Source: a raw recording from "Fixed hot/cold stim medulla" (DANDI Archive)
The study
The authors image live larval zebrafish while the water flowing past them is warmed and cooled, to ask how neurons of the medulla represent hot and cold. Optical planes through the hindbrain were recorded one after another, each during its own run of the same roughly 18 min temperature sequence.

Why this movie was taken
It is one plane (index 4) of fish 90, 5 days post fertilisation, nac -/-; Elavl3-H2B:GCaMP6s, aimed at the medulla; neighbouring regions may be included. The indicator sits in neuronal nuclei: each small spot is a nucleus, brighter when its neuron is active. One grey panel, 0-1068 s, 171 frames, each a 6.3 s average of 15 raw frames, so fast events are blurred; 0.893 µm per pixel, field about 400 µm wide. Fixed contrast, light smoothing, no motion or bleaching correction; focus may drift, and speckle is photon noise. Approximate temperatures: 24.8 °C at start; cooling to 18.4 by 77 s; warming to 25.3 by 103 s, 30.7 by 160 s and 33.6 by 224 s; about 32 until 319 s; cooling to 18.4 by 413 s; about 25 at 540-623 s; about 32 at 662-733 s; 25.6 by 808 s; about 18 at 922-969 s; 29 by 1006 s; 25.2 by 1051 s; 29.8 at end. Not chosen for its content; it may be uneventful.

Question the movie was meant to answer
Does nuclear fluorescence change with water temperature, and if so, in which nuclei, where and when?

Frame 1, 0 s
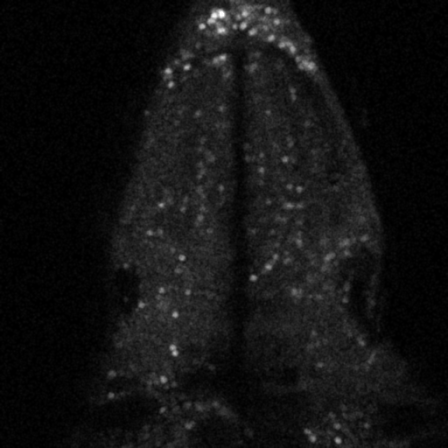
The hindbrain of a 5-day-old zebrafish is being filmed alive, with a calcium indicator fixed to the chromatin of most of its neurons. Firing lets calcium into the cell and on into the nucleus, so each nuclear spot reports its own neuron's recent activity, smoothed over several seconds.

The plane holds two roughly mirror-image halves either side of a dark midline. Nuclei crowd into a band across the narrow end, probably the caudal medulla, and are sparser through the halves, in loose rows beside the midline and in an oblique string on one side. The dim tissue between them is probably mostly neuropil and fibre tracts, which a nuclear indicator leaves nearly unlabelled. More nuclei lie beyond the broad end, perhaps in a neighbouring region.

In other larval zebrafish work, trigeminal sensory neurons carry temperature into the hindbrain, where some neurons follow temperature itself and others its rate of change, before premotor circuits adjust swimming. Cooling, then heating, will test which nuclei here respond.

At 24.8 °C the system is at its starting point: a minority of nuclei stand out, most brightly in the narrow-end band. One frame cannot separate ongoing firing from stronger indicator expression, so this is the baseline for comparison.

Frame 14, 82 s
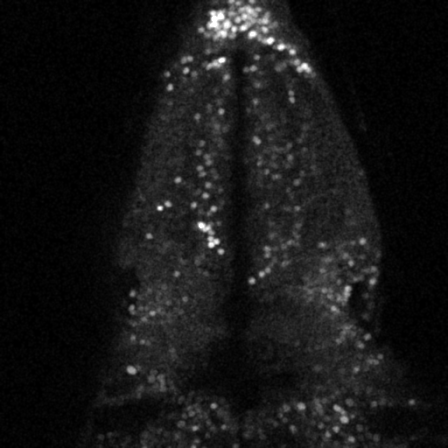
Cooling to about 18 °C is accompanied by brightening in selected neurons, a candidate cold response. The clearest is a tight medial cluster about halfway along one half. Its nuclei are faint until about 31 s, emerge by 44-57 s, then brighten and grow in number through 82 s as the water passes its coldest. The caudal band also brightens progressively, by about half, as do nuclei around the lateral gap in the opposite half.

Calcium is probably accumulating in these nuclei as cold-driven input sustains firing. Cold can also brighten the indicator and slow calcium clearance. The dim neuropil barely changes, arguing against a purely uniform effect, but nuclei of the oblique string, including the one at its midline tip, roughly double, so brightening is not confined to the cluster.

Focus has also shifted: several nuclei bright at 0 s are gone by 13 s, and the lateral gaps change shape. Newly visible cells, especially near those gaps, may simply have entered the plane, and tilt could explain the cluster's one-sidedness. Rewarming will test whether it follows temperature; this phase cannot separate absolute cold from the act of cooling.

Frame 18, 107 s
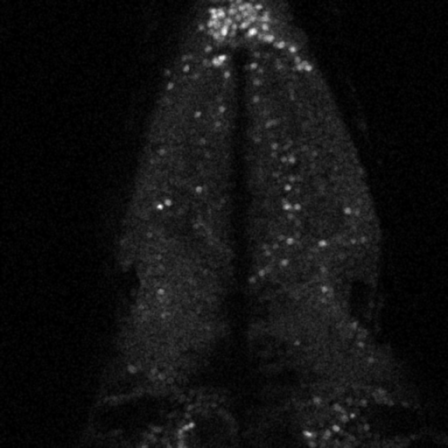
As the water rewarms to about 25 °C, the candidate cold response collapses, but this is weak evidence that the neurons stopped firing. The medial cluster stays bright at 88 s, drops sharply by 94 s and is nearly gone by 107 s. Falling cold drive and calcium clearance could do this within seconds. Yet nuclei around the lateral gap vanish together, the gap changes shape, and a rounded dark profile appears beyond the broad end, so the plane has moved to different tissue.

The earlier cold reading therefore needs weakening: the cluster's rise and fall could both be focus moving with temperature.

Nuclei emerging in a column in the opposite half are ambiguous for the same reason, as is one beside the oblique string that peaks around 94–101 s: warming-driven activity, or a cell crossing focus. The lateral pair persists, and the caudal band remains bright though somewhat dimmer, so these make better cells to follow.

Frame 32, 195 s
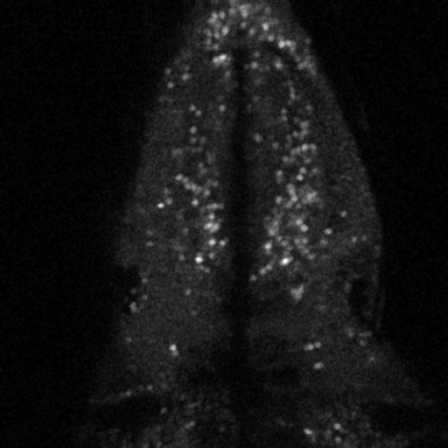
After the water first reaches about 30.7 °C, at 160 s, many neurons seem to be recruited in both halves of the medulla, the strongest heat-response candidate so far. Only scattered nuclei are lit through 151 s. Two columns flanking the midline emerge by 163 s, then fill in through 195 s, although the water is then slipping back to about 28.6 °C. A lagging or accumulating heat response would fit that better than one to warming rate.

Nuclei beside one lateral gap behave differently. They flare together at about 170 s, just after the peak, and are dark again by 182 s as the water cools, while neighbouring cells stay put. A brief calcium rise, probably from heat-driven sensory or motor activity, explains this better than drift.

The nucleus beside the oblique string also brightens about fourfold from 138 to 163 s, starting soon after warming begins at about 135 s, then dips as the water cools slightly. The string itself stays in place with little change, supporting real activity.

Focus remains a rival for the columns. The rounded profile beyond the broad end fades, and the caudal band changes pattern as it dims, so that dimming is not safely reduced firing. One partner of the lateral pair also fades.

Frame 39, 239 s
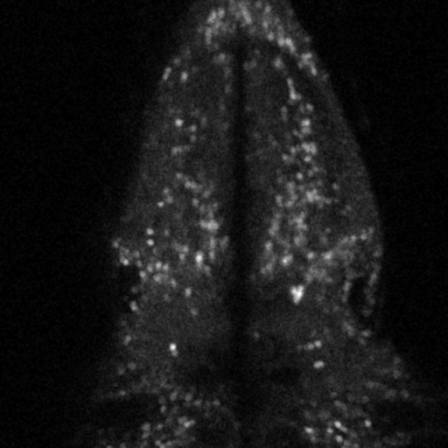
Around the heat peak (33.6 °C at 224 s), the nuclei beside one lateral gap fire up again, joined by others beside the opposite gap. They are dark through 207 s, faint at 214 s, strongly lit by 220 s and form oblique bands on both sides by 226 s. The band that flared at about 170 s, and fell silent as the water cooled to 28.6 °C, thus returns as it passes 32 °C. More nuclei also light beyond the broad end. A compact medial cluster below one column, already faint at 182 s, brightens more gradually through 239 s.

This is better evidence for calcium entry than earlier changes. At 226 s the oblique string, the medial columns and the gap outlines closely match 195 s, so focus alone explains it poorly, though slight tilt remains possible.

Nuclei smear along the body axis at 214 s and again at 232-239 s, suggesting the fish moved, so column dimming is unreliable. In other work, freely swimming larvae move faster at 34.5 °C and above than at 28.5 °C (PMC4294643). The bands may therefore reflect heat input, motor drive or sensory feedback from movement.

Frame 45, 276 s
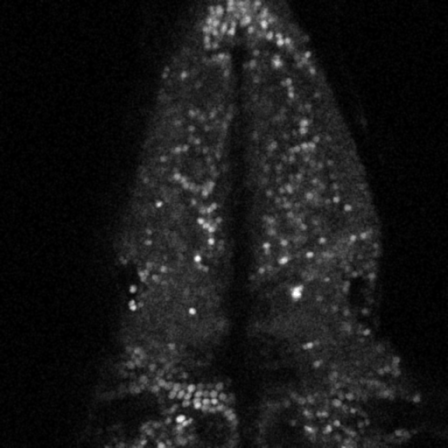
With the water holding near 32-33 °C, the fish probably keeps making movements: nuclei smear along the body axis again at about 251 and 264 s. The heat-recruited population meanwhile thins unevenly. The compact medial cluster stays bright throughout, making it a candidate for a sustained heat response. Beside one lateral gap, the outer part of the oblique band fades early, a more rostral row lights at 258 s, and the rest is weaker by 276 s. The hazy look of the column nearest the cluster is partly this movement. Adapting sensory input or waning motor drive could explain the thinning, but so could focus.

The most striking change is probably not activity. A packed sheet of nuclei beyond the broad end, faint at 239 s, appears within one frame at 245 s, is full by about 258 s, then steady. It follows the movement at 239 s, so the fish may have settled into a slightly different position. Its similarly bright, evenly spaced neighbours look like a cell layer entering the plane, and rounded profiles return beside it. In the adjacent medulla, one nucleus fades as another brightens nearby, while the caudal band sharpens. Tissue movement or tilt therefore probably explains much of this interval, although coordinated activation of the sheet cannot be excluded.

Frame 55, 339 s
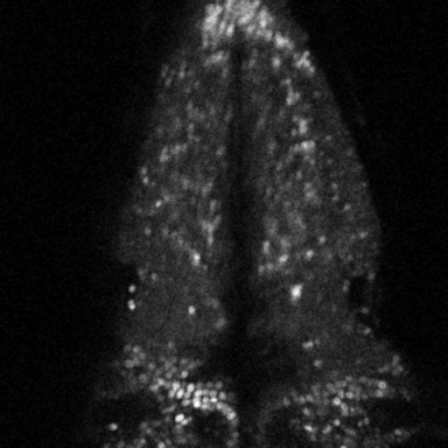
Through the rest of the roughly 32 °C hold, the heat-recruited population mostly keeps its state. The compact medial cluster stays bright and the columns keep much the same nuclei to 327 s, with a brief change around 295-308 s that largely reverses by 320 s. Nuclei beside one lateral gap flare once more at 314 s and are dim by 320 s, when slight smearing also suggests movement. Continued heat drive would explain these patterns, but for the cluster stable position and high resting fluorescence could too.

About 20 s into cooling, the fish probably moves strongly. At 339 s, nuclei through the caudal medulla are drawn out along the body axis, while those beyond the broad end stay round, as if trunk contractions tug a hindbrain held more firmly at its rostral end. The water is still about 29 °C, and similar smearing recurred during the heat, so this is more likely part of the same restless phase than a response to cooling itself. The dimmed columns therefore do not show that neurons fell silent.

A matching row of nuclei appears in the opposite half beyond the broad end, strengthening the view that the packed sheet is an anatomical layer entering the plane. The medial cluster remains bright, so it shows no clear cooling-related decline yet.

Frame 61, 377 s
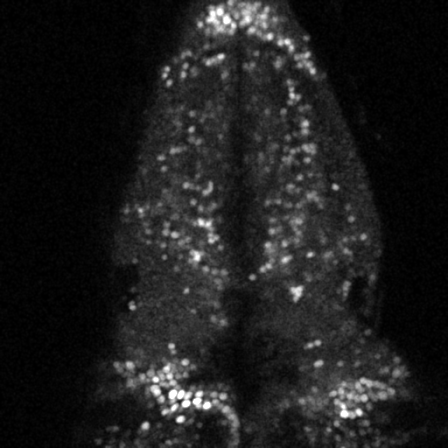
With the water cooling from about 29 to 24 °C, the medulla shows a new mix of nuclei, and a sinking or tilting focal plane probably explains much of it. By 346 s the drawn-out nuclei are round again and the columns are back, so the 339 s dimming was movement, not silence.

From about 358 s, single nuclei join the inner ends of the columns on both sides, forming a V that nearly meets at the midline. An isolated nucleus rostral to it fades by 371 s, dim tissue starts to bridge the midline, and the layer beyond the broad end brightens and is rearranged, all of which point to new tissue. A medial group halfway along one half is bright at 358 s, weaker at 364-371 s and bright again at 377 s; returning cold drive could explain it, but so could focus.

The compact medial cluster stays bright nearly a minute into cooling. That weakens my sustained-heat reading: unless its firing outlasts the stimulus, high resting fluorescence fits better.

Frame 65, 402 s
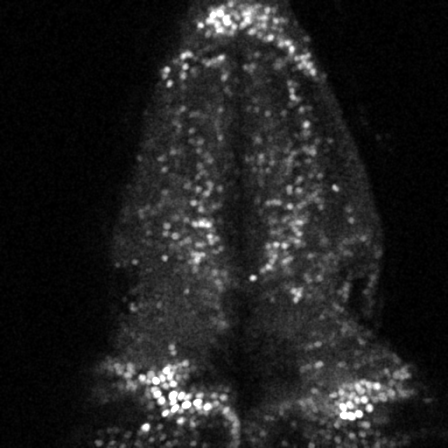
As the water cools from about 24 °C to 20 °C, medullary nuclei mostly brighten further rather than lose a heat response. The columns flanking the midline are now brighter than during the heat, which argues against reading them simply as heat-driven. Either cold also excites some of these cells, or cold brightens the indicator, or different cells now occupy the plane. The nucleus at the midline tip of the V brightens steadily without moving, roughly doubling by 402 s, making it the clearest single-cell cold candidate. The opposite arm of the V fades from 383 s, however, so the plane may be tilting through that row.

The compact medial cluster weakens only slightly, resolving from a clump into separate nuclei by 402 s. A nearby pair of nuclei rostral to it dims too and faint new nuclei appear around the lateral gap, favouring slow focus drift over loss of heat-evoked calcium.

Meanwhile the caudal band and a group lateral to it brighten, as in the first cooling. Repetition makes temperature dependence plausible, whether through cold input or the indicator itself. The medial group halfway along one half stays bright, with no surge so far.

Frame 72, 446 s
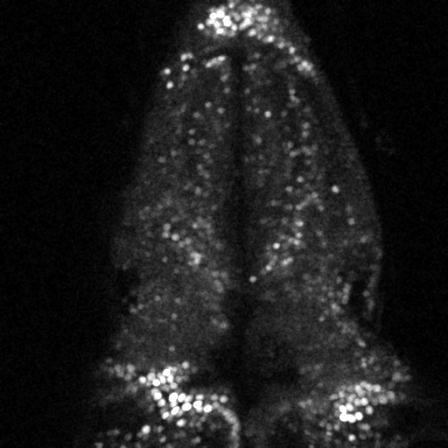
With the water arrived at about 18.4 °C by 413 s and held there, many medial neurons lose fluorescence on both sides. The columns are at their brightest yet at about 415-420 s, then thin over some 30 s. The medial group halfway along one half fades last, from about 433 s, and is largely gone by 446 s. The midline-tip nucleus also dims from 433 s without moving.

Because the water stays cold, ending cold drive cannot explain this. Neurons that respond to the act of cooling, or that adapt within tens of seconds of reaching the cold, could fade this way; a steady temperature code could not. The caudal band stays bright, as a sustained cold response would.

The fading is selective: a pair just lateral to the medial group, several nuclei in one V arm and the cell layer beyond the broad end persist, so uniform dimming of the indicator is not the cause.

Focus still competes, because tissue may go on moving after the water has settled. The compact medial cluster has largely faded by 427-433 s as nuclei emerge between it and the lateral gap, and the opposite gap enlarges. Its loss is therefore poor evidence that heat-driven firing ended.

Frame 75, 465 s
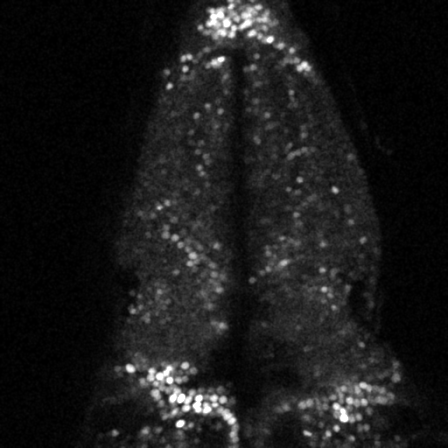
The medulla keeps losing fluorescence in medial neurons on one side while the water holds near 18 °C, and a slow tilt or drift of the tissue through focus probably explains most of it. In the V arm that carries the midline-tip nucleus, most nuclei dim gradually from 446 to 465 s, including the tip nucleus itself, and the column above thins. The opposite arm stays lit and resolves into a clearer string of nuclei. Adaptation to constant cold could produce the fading, but not the other signs of new tissue: beside one lateral gap a row of nuclei fades as two discrete nuclei sharpen nearby, while others emerge around the opposite gap. Beyond the broad end, the cell layer is rearranged and extends toward the midline.

One nucleus in the fading arm stays bright, at the place where the nucleus beside the oblique string lit during warming. If it is the same cell, it is not purely heat-responsive; a different cell at another depth is equally possible.

The V-arm nuclei I cited at 446 s as evidence of selective fading have now largely dimmed too, so that support for adaptation weakens. The caudal band stays bright with little net change, as sustained cold would predict.

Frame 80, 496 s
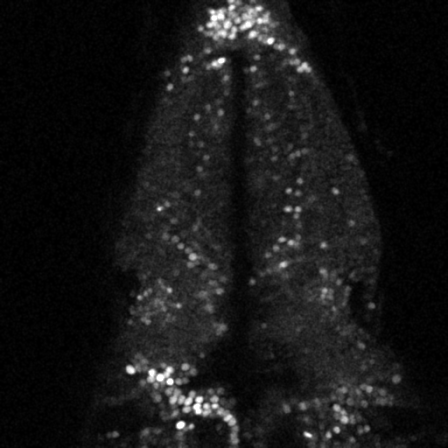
Neurons in the half with the midline-tip nucleus regain fluorescence although the water is still near 18 °C, so temperature is not the immediate cause and tissue passing through focus probably is. About halfway along that half, a small medial group is faint at 477 s, distinct by 484 s and brighter by 490-496 s. Over the same period, the outer part of the V arm resolves from haze into a row of discrete nuclei. Spontaneous or slowly building firing in the cold could raise nuclear calcium, and the tip nucleus and its bright neighbour stay in place, so there is no large sideways shift.

Sharpening, however, fits a small change in depth better than calcium entry. In the same half, the layer beyond the broad end dims while its partner opposite stays bright, as slight tilt would produce. Nuclei also fill in beside both lateral gaps as the opposite column thins. After more than a minute at constant temperature, such turnover shows that the tissue lags the water or drifts on its own.

The caudal band remains bright and almost steady, which keeps it compatible with a sustained cold response.

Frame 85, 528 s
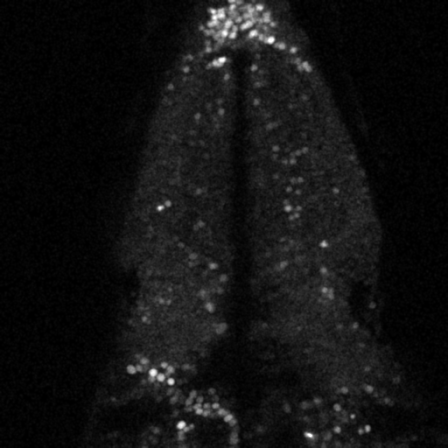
Rewarming begins at about 497 s, from 18 °C to about 23 °C by 528 s, and neurons across both halves lose fluorescence together. The V arm with the midline-tip nucleus goes first: its outer row blurs and dims from about 509 s and is almost gone by 528 s, along with the tip nucleus. The opposite arm fades mainly after 515 s. Compact groups medial to both lateral gaps are bright at 515 s, then also thin. Withdrawal of cold drive with slow calcium clearance fits this timing, and fading a few tens of seconds into rewarming recalls the end of the first cooling.

Tissue moving through focus is still a strong rival: the layer beyond the broad end thins too, while a few other nuclei appear in the medial column. The bright nucleus at the heat candidate's position beside the V arm also goes dark as the water warms, the opposite of a heat response.

The loss is not uniform. A lateral pair stays bright, its second nucleus becoming clearer, and a lone nucleus lateral to the fading V arm brightens in place, so general dimming is unlikely.

The V-arm recovery at 496 s was therefore brief, which favours passage through focus. The caudal band starts to dim only after about 515 s.

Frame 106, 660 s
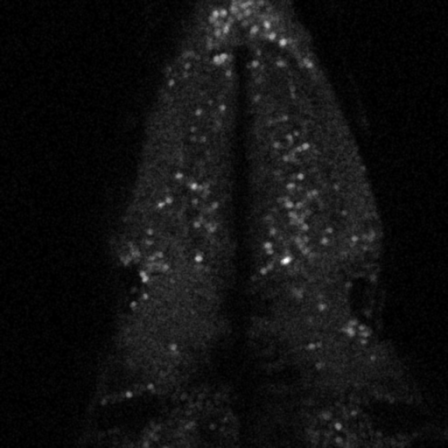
Warming appears to recruit medullary neurons again, after a phase in which tissue probably just moved through focus. Between 528 and 553 s, as the water finishes rewarming to 25 °C, the layer beyond the broad end dims sharply, the medial nuclei near it fade, the caudal band dims and an oblique string appears in the opposite half. The layer keeps fading through 616 s at constant temperature, so drift fits best.

As the water then warms from 623 s toward 32 °C, a nucleus beside the string, faint at 591 s, brightens strongly by 641 s while the string stays in place or dims. It probably matches the cell that brightened during the first warming. A nearly mirror-image nucleus brightens abruptly at 660 s, when the medial columns and nuclei beside both lateral gaps also fill in. Lighting up beside an unchanged string supports heat-driven calcium entry, probably from sustained sensory input.

The repetition itself is weaker support, because the whole view at 640 s closely matches that at about 157 s: the same tissue returns with the same temperature. The first cell was also somewhat brighter at 609-616 s, before warming, and a nucleus at its place was lit at 18 °C until 515 s. Depth change still contributes.

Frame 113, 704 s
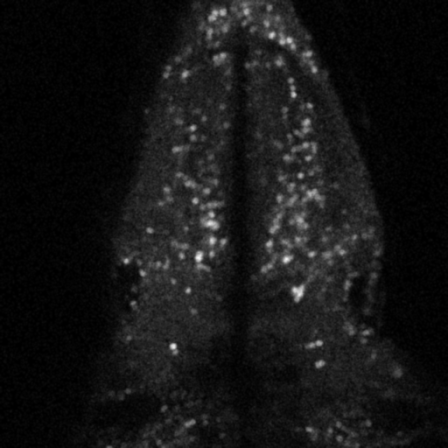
Neurons on both sides of the medulla are being recruited further as the water holds near 32 °C, with apparently different response kinetics. Nuclei beside one lateral gap flare together at 666 s, ease, and flare again at 685 s, then look dim at 697 s, when slight smearing of other nuclei suggests movement and makes that dimming less certain. The gap outline barely changes between flares. Repeated brief calcium rises in the same cells fit this better than drift: intermittent motor bursts or fluctuating sensory drive, rather than one adapting response.

Medial columns instead fill in over tens of seconds, consistent with sustained heat input. The compact medial cluster is hazy until 678 s, then clear by 691 s and bright by 697 s. In both heatings it brightens late, which revives the heat response I had doubted at 377 s in favour of high resting fluorescence.

Focus still contributes: nuclei below the opposite gap fade as others emerge above it, and the layer beyond the broad end is rearranged. Temperature-linked tissue movement could also repeat with each heating, so recurrence alone does not prove firing.

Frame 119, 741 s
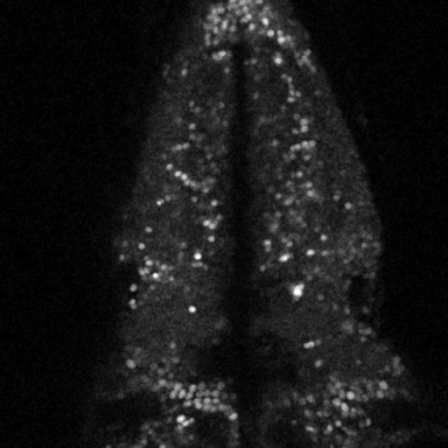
The hindbrain is probably shifting in depth late in the heat hold, much as it did in the first heating, so most of this turnover is better read as new tissue than as firing. The packed layer beyond the broad end emerges from about 722 s in one half and is full by 735-741 s, with its counterpart opposite lagging as tilt would produce. It starts before cooling at 733 s, so cooling cannot be the trigger. Nuclei look smeared at about 716 and 735 s, so the fish probably moved, and as at 239-245 s the layer appears just after such a movement. Slow warming of the tissue or its mount, with the fish resettling, is a plausible cause.

In the adjacent medulla, a bright lateral pair persists to 729 s, then fades as a nucleus caudal to it brightens. The oblique string sharpens and the caudal band fills in. A similar exchange accompanied this layer around 245-258 s.

Nuclei beside one lateral gap flare again at about 710 s, dim by 735 s and relight at 741 s, still intermittent rather than steady. The hazy columns at 735 s are at least partly movement, so fading heat drive is not shown. The compact medial cluster stays bright throughout, compatible with sustained heat-driven calcium, though high resting fluorescence also fits.

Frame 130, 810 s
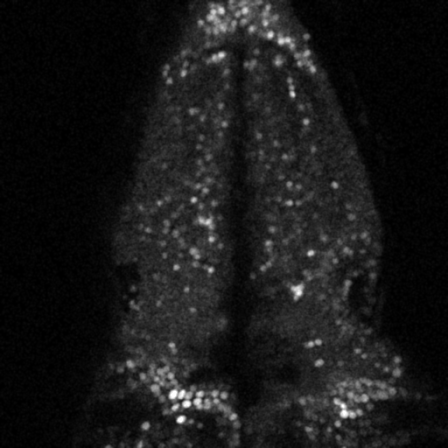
Nuclei beside one lateral gap give their brightest flare yet at 748 s, some 15 s into cooling, while the water is still about 31 °C, and are dim again at 754 s. So brief a rise in cells already seen to flare in the heat is probably a calcium burst, perhaps with swimming drive, rather than drift.

The medial columns lose fluorescence more slowly as the water cools to 25.6 °C. They stay full to about 766 s. One column then thins from about 779 s, while the other keeps much of its brightness to 810 s although its individual nuclei change. Part of this is probably calcium clearing as heat drive falls. Near the compact medial cluster, one bright nucleus fades between 779 and 810 s while its lateral neighbour, the cluster and the pair rostral to it stay in place, so a large shift in that half is unlikely.

Depth change still contributes. The layer beyond the broad end dims sharply by 754 s, then returns rearranged and brighter by 810 s, and a bright medial nucleus in the opposite half is replaced by others nearby.

The cluster is still bright 77 s into cooling, again favouring high resting fluorescence or very slow calcium decay over close temperature tracking. The medial group halfway along the opposite half brightens again at 810 s, a possible cold candidate.

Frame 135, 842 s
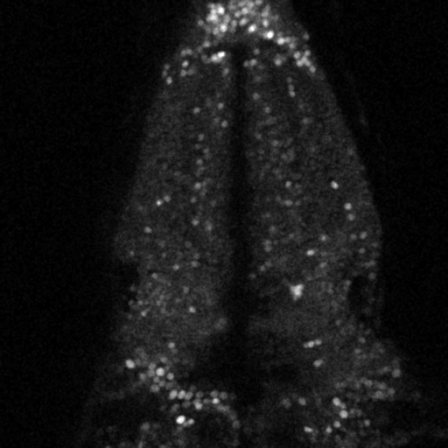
Medullary neurons lose fluorescence mainly in the half opposite the compact medial cluster, and the tissue there is probably passing through focus, since the water is almost steady near 25 °C. The medial group halfway along that half fades by 817 s and is nearly gone by 823 s. Neighbouring V-arm and column nuclei then thin more gradually. Calcium clearance could be this quick, but faint nuclei also fill in beside that half's lateral gap, whose outline changes, and the layer beyond the broad end dims. The group's brightening at 810 s was therefore brief, making it a poor cold candidate.

The other half is steadier. Its compact cluster and the small groups rostral to it remain in place and bright, again favouring high resting fluorescence. The heat-candidate nucleus beside the oblique string fades, as expected if heat drive has ended, but the string dims too, so depth change may contribute.

The caudal band brightens slightly by 842 s with hardly any further cooling. It is now brighter than during the earlier hold at 25 °C, so it does not report the present temperature alone; slow tissue cooling, a lasting response or depth change could each explain the difference.

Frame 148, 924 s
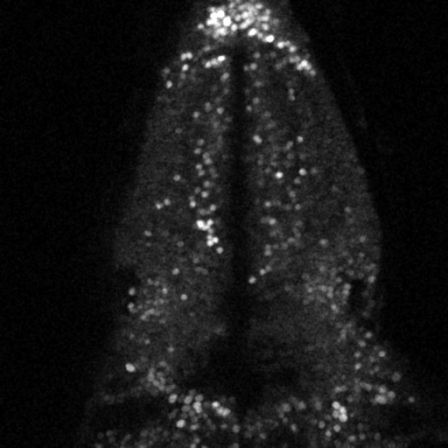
Neurons halfway along the half opposite the compact cluster may be firing again as the water cools from 24.5 °C at 865 s to 18 °C. The medial group there is faint at 898 s, bright by 911 s, and larger and brighter by 924 s. The midline-tip nucleus on the other side also strengthens from about 898 s and holds its position, while the caudal band brightens for the third cooling. A comparable medial group rose in the first two coolings, so calling it a poor candidate at 842 s was premature. Cold input would explain this late build-up better than the start of cooling.

The repetition is not independent evidence, however. The whole view at 924 s closely matches that at 82 s, in the oblique string, the lateral gaps and the bright group alike, so the same tissue has come back into the plane with the cold. Whether these cells would also be bright at this depth in warm water is not tested.

Tissue movement is clearly present. The compact cluster shrinks from about 873 s, is much weaker by 898 s and gone by 911 s, its rostral pair fades, and nuclei emerge beside both lateral gaps. That exchange resembles 427 s, so the cluster probably leaves the plane rather than falling silent.

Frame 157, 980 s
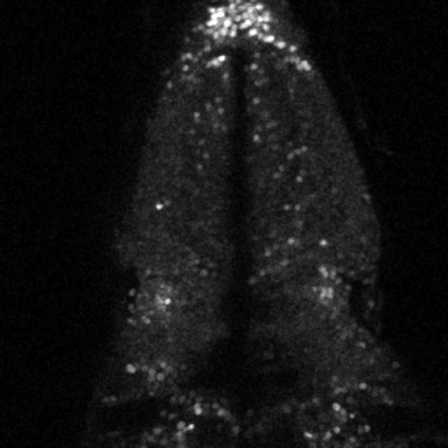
Neurons of the medial group lose fluorescence while the water is still about 18 °C, so sustained cold drive, which I proposed at 924 s, now looks wrong. The group stays bright to 936 s, dims from 942 s and is nearly gone by 967 s, before rewarming starts around 969 s. The midline-tip nucleus and the string running from it fade over the same period. An adapting cold response with calcium clearance could decay like this, and a similar fading at constant 18 °C occurred around 433-446 s. Tissue passing through focus explains the wider pattern better: in the same half a V-arm row emerges by 955 s and is nearly gone by 980 s, and the cell layer beyond the broad end gives way to a rounded profile.

Compact groups medial to both lateral gaps are bright at 980 s, as rewarming begins. Similar groups were bright at 515 s, also early in rewarming from 18 °C, and near symmetry allows a warming-evoked response, probably through trigeminal input. Yet the views at 520 and 980 s match as a whole, and one group was already changing at 955 s, so drift competes. The caudal band stays bright to the end of the cold, making it the steadier cold candidate.

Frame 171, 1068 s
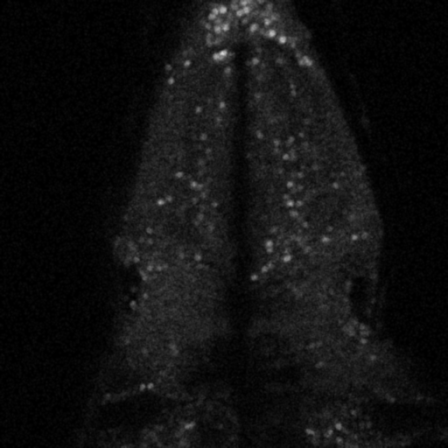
Two nuclei near the midline follow this short heating closely enough to be the movie's best heat candidates. The nucleus beside the oblique string is dark at 1011 s, lights at 1018-1030 s after the water reaches 29 °C, is dark again at 1043-1055 s as it cools to 25.2 °C, and relights at 1062-1068 s as it warms to 29.8 °C. Its near mirror-image partner does much the same. The string stays in view throughout, so passage through focus explains this poorly; heat-driven input, lagging the water by about 10 s, fits better. Indicator brightening would go the other way.

The columns flanking the midline are nearly dark at 993 s and recover many nuclei by 1011-1018 s, but far fewer than in the long heatings, staying lit to about 1043 s. They dim toward 1068 s although the water is warming again, which weakens simple temperature tracking.

Depth also changes: the oblique string fades by 993 s and returns from 1005 s, and the layer beyond the broad end is lost. The groups medial to the gaps are gone by 993 s, during warming, so my warming-evoked reading at 980 s now looks doubtful. The midline-tip nucleus is faint at 999 s and recovers by 1049 s, largely as the water cools. The caudal band dims with rewarming, keeping it the better cold candidate, though its nuclei also change.

